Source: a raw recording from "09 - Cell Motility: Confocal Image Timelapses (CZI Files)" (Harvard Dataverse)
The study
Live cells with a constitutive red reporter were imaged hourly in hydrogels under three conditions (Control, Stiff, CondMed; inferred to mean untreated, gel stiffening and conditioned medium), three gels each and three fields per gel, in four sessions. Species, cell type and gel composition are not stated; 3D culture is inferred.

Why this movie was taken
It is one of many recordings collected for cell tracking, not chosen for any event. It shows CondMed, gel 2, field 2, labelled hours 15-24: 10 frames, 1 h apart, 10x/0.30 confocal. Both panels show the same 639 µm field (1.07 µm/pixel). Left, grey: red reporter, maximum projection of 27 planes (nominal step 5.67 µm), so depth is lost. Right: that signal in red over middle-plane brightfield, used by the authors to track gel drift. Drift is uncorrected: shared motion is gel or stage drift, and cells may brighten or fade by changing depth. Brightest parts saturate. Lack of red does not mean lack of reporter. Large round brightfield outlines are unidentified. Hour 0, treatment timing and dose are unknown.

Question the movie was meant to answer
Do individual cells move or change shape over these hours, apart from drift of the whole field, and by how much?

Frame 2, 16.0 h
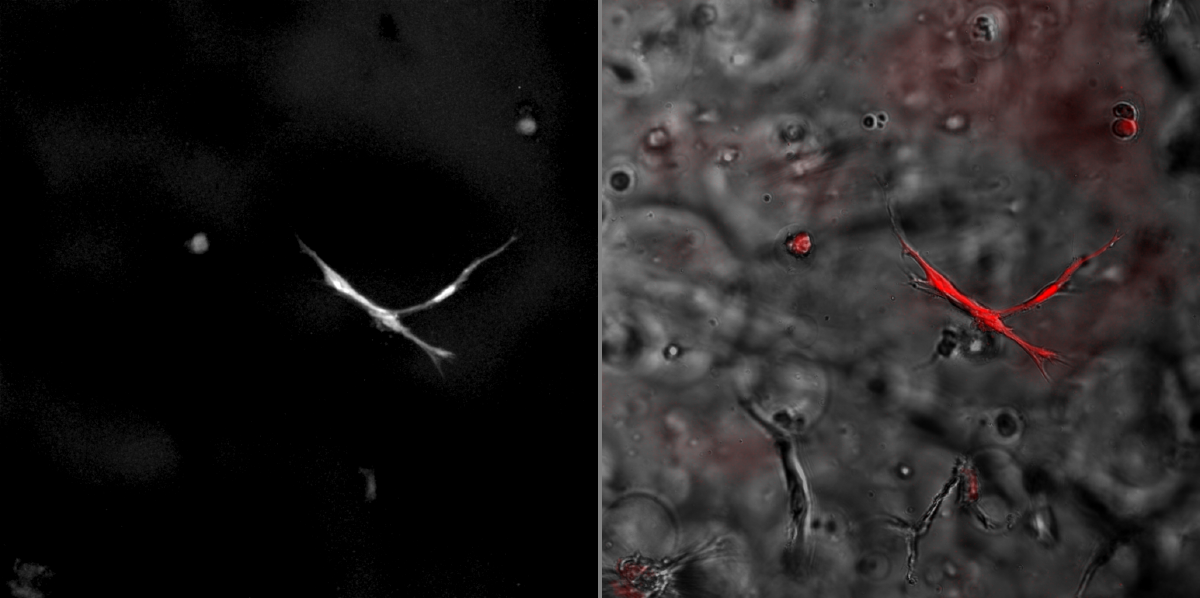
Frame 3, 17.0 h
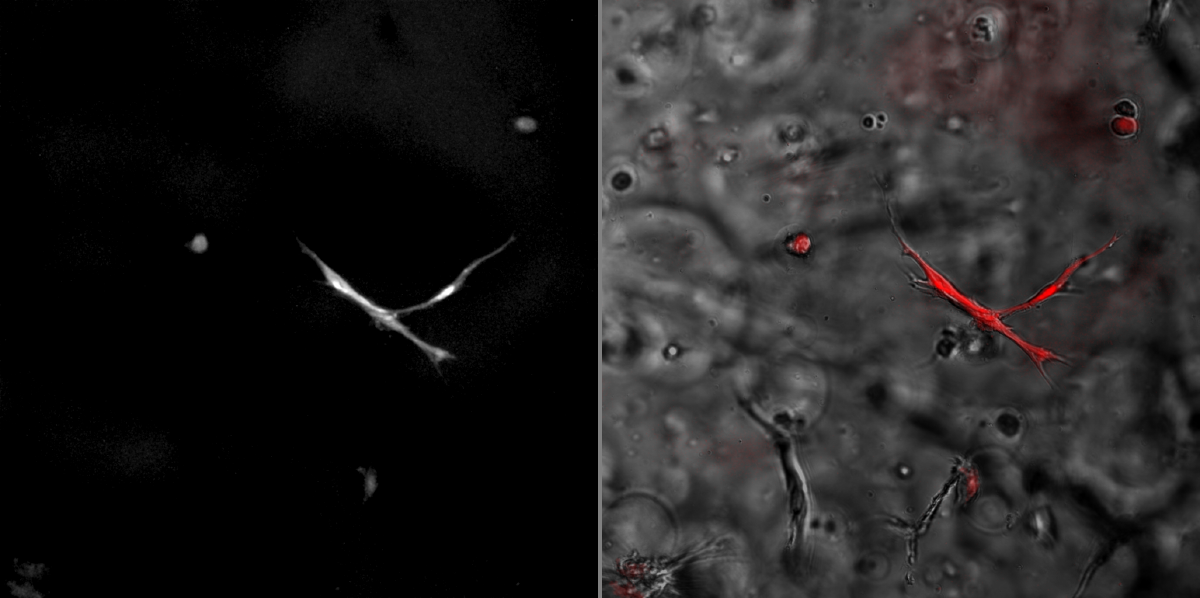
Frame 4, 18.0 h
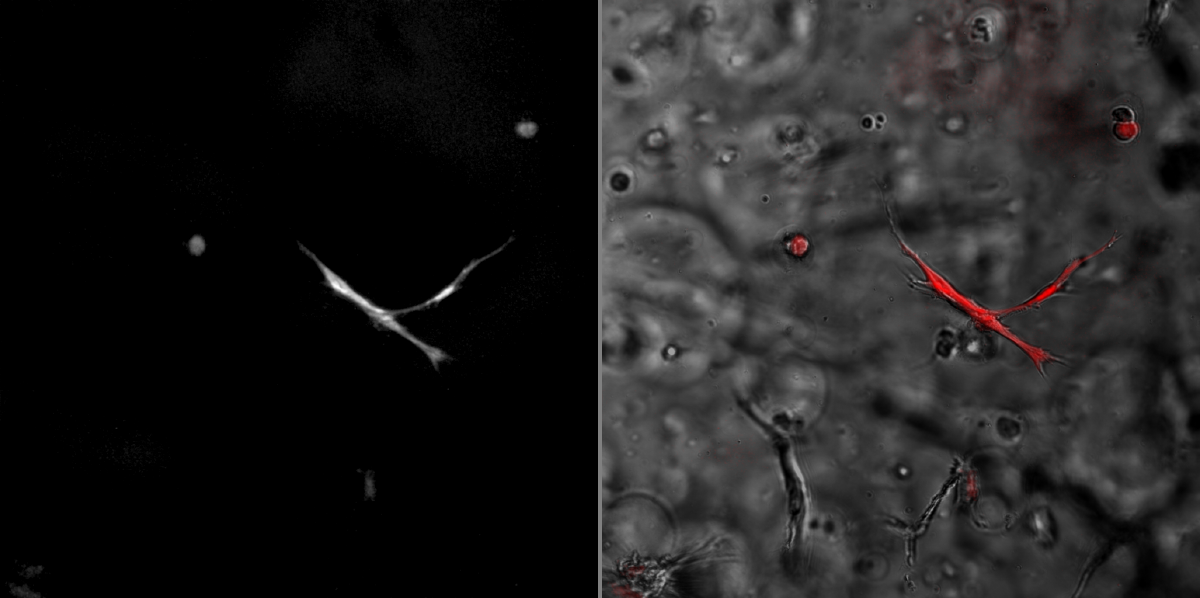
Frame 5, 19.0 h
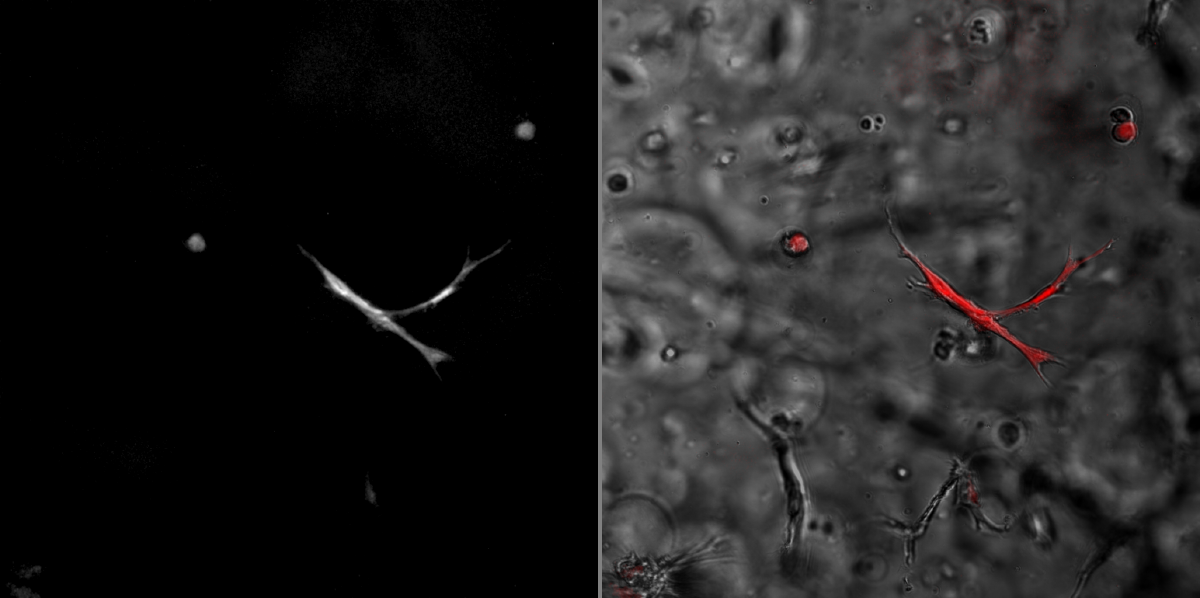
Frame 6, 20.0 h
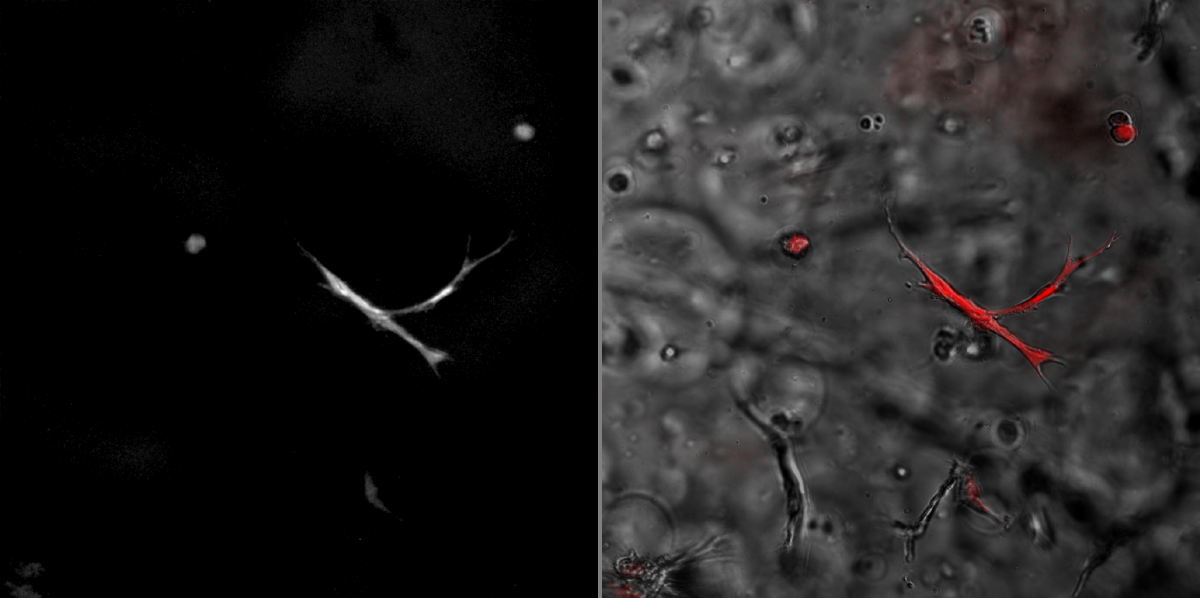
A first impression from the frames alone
A cell probes one route repeatedly, balls up, then sends its body along the same route. Seen: a thin process follows the round outline at 16 h, is gone at 17 h, returns at 18-19 h and is reporter-filled at 20 h (about 60 µm end to end). The cell is compact at 21-22 h. Its body then shifts about 25 µm along the same course at 23 h, while debris and outlines nearby hold position and focus. Inference: earlier probing may have left something usable, such as adhesive residue, a degraded track or a retraction fibre, or the interface may simply be the easiest path. The compact phase between the longest reach and the translocation suggests a failed reach, reset and second attempt rather than smooth crawling. One cell cannot separate route memory from a fixed easy path.

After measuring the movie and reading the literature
Cell reaches out, rounds up, then moves over
One small cell, the only one of 33 tracked objects confirmed to shift its body, moved about 26 micrometres in an hour towards a side where arms had come and gone, but its new position matched only one of the four earlier arms well, so nothing here shows that it remembered a route.

First, what could not be done. The reader's idea needs many translocations compared with earlier probing; there is one. It also needs depth, matrix and adhesion imaging, which the movie lacks. So the cause is untested.

A small red cell lies against the tip of a weakly labelled branched cell, beside a round outline with a speck of debris on its far side. In brightfield, aligned on the neighbour, a process is present in four frames (16, 18, 19, 20 h) and absent at 17 and 22 h, with static regions nearly unchanged; this holds with either compact frame as the reference. Red enters the process region at 20 h. The red cell is 49 µm long then and 30 µm at 22 h, and its centroid moves 25.9 µm between 22 and 23 h, after earlier steps of at most 8.7 µm. Local drift over that hour is under half a pixel.

"Same route" is too strong. The process centre line lies about 14-19 µm apart at 18 and 20 h and the process forks at 19 h. The 23 h body matches one of four processes well (20 h, 0.79) and the others at 0.46, 0.01 and 0.42. Pooled, the overlap is high (0.78-0.94), but turning the body mask 10 or 20 degrees overlaps better, so agreement is by sector. Against my own reading, the 20 and 23 h courses do agree, and mask overlap between 18 and 20 h varies from 0 to 0.76 with settings. The cell also had an up-left spur at 15-18 h, and a stub points elsewhere at 21 h. The 16-19 h process carries no detectable red and may belong to a neighbour.

Could the recording make this? Red is a maximum projection and brightfield one plane, so paths at different depths could look shared, or one path shifted; neither is excluded. Hourly frames hide what happened between. The appearance of processes and the body shift are not explained by drift or projection of a still scene.

Of 33 tracks in six movies, this is the only confirmed step of 15 µm or more; five others, viewed, were not clear translocations. No clear repeat appears in five other movies. Nothing is claimed beyond this one cell.

Protrusion-retraction cycles before migration in hydrogels are published (PMC6175826), as are footprints (PMC8257581) and interface guidance (PMC10980809). What is left is one more instance, most simply explained by an open side or fixed landmark, which is inference. The record mentions none of this.

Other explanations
(a) Route memory (residue, degraded track, retraction fibre). For: 20 and 23 h courses agree (0.79, against 0.33 at -20 and 0.78 at +20 deg) and 23 h overlaps the pooled processes by 0.78-0.94. Against: agreement with 16, 18 and 19 h is 0.46, 0.01, 0.42 and rises on rotation by +20 to +40 deg; in the pooled test 6-11% of all rotations do as well and +10 or +20 deg is better, so it shows a shared sector only; no residual line is seen in BF at 17 or 22 h, though 10x could miss it. About 8%.
(b) The unlabelled process at 16-19 h belongs to the branched or another cell. For: no red in it; its base meets an unlabelled column. Against: at 20 h red runs beside it, and red is offset a few px from BF on one of two round cells. About 18%.
(c) Drift, focus or projection artefact of the whole sequence. Against: neighbouring stem and mote hold. About 4%. The loss of red at 24 h is separate; depth change and reporter loss cannot be told apart.
(d) Failed reach and reset. A description: 17 h was as empty of process as 22 h without a translocation following.

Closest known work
Nearest opened: PMC6175826 (passages). MDA-MB-231 cells in plastic IPN hydrogels: motility of many cells is preceded by oscillatory protrusions; Fig. 2i caption: 'protrusion and retraction cycles prior to migrating' (figure not seen); protrusions open channels that cells then use. Same: repeated reach and withdrawal, then translocation. Differs: known cells and gel, matrix displacement measured. Left as new: only one more instance, in an unidentified cell beside a curved outline.
PMC8257581 (opened at passages): MDCK footprints on 1D and 2D patterns attract cells to visited areas. Same: spatial memory. Differs: body trajectories on conditioned substrates, not 3D protrusions.
PMC10980809 (opened at passages): microinterfaces guide rapid 3D migration. Same: interface as path. Differs: spheroid outgrowth.
PMC10431708 (not opened; abstract opening): fibroblast tracks as spatial memory for cancer cells.
PMC8942371 (not opened; abstract opening): cells probe by protrusion-retraction cycles.

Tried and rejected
Red segmentation in a check merged the cell with haze at 22 h (88 µm, false); replaced in a check, which finds no object at 24 h because haze raises the threshold, so no 23-24 h step is given. My first statement that the 20 h process nowhere overlaps the 18 h one was withdrawn: the result runs from 0 to 0.76 with reference, threshold and tolerance. My first description of 16-19 h as all rim-hugging was narrowed to 18 h. Large steps of 5 other tracks rejected after viewing. Masks include BF edge fringes and are cut by the region box; red may be offset from BF by a few px; angles use hand-picked points. A shuffled-direction test was abandoned: one translocation. Activity map used only to look for moving cells.

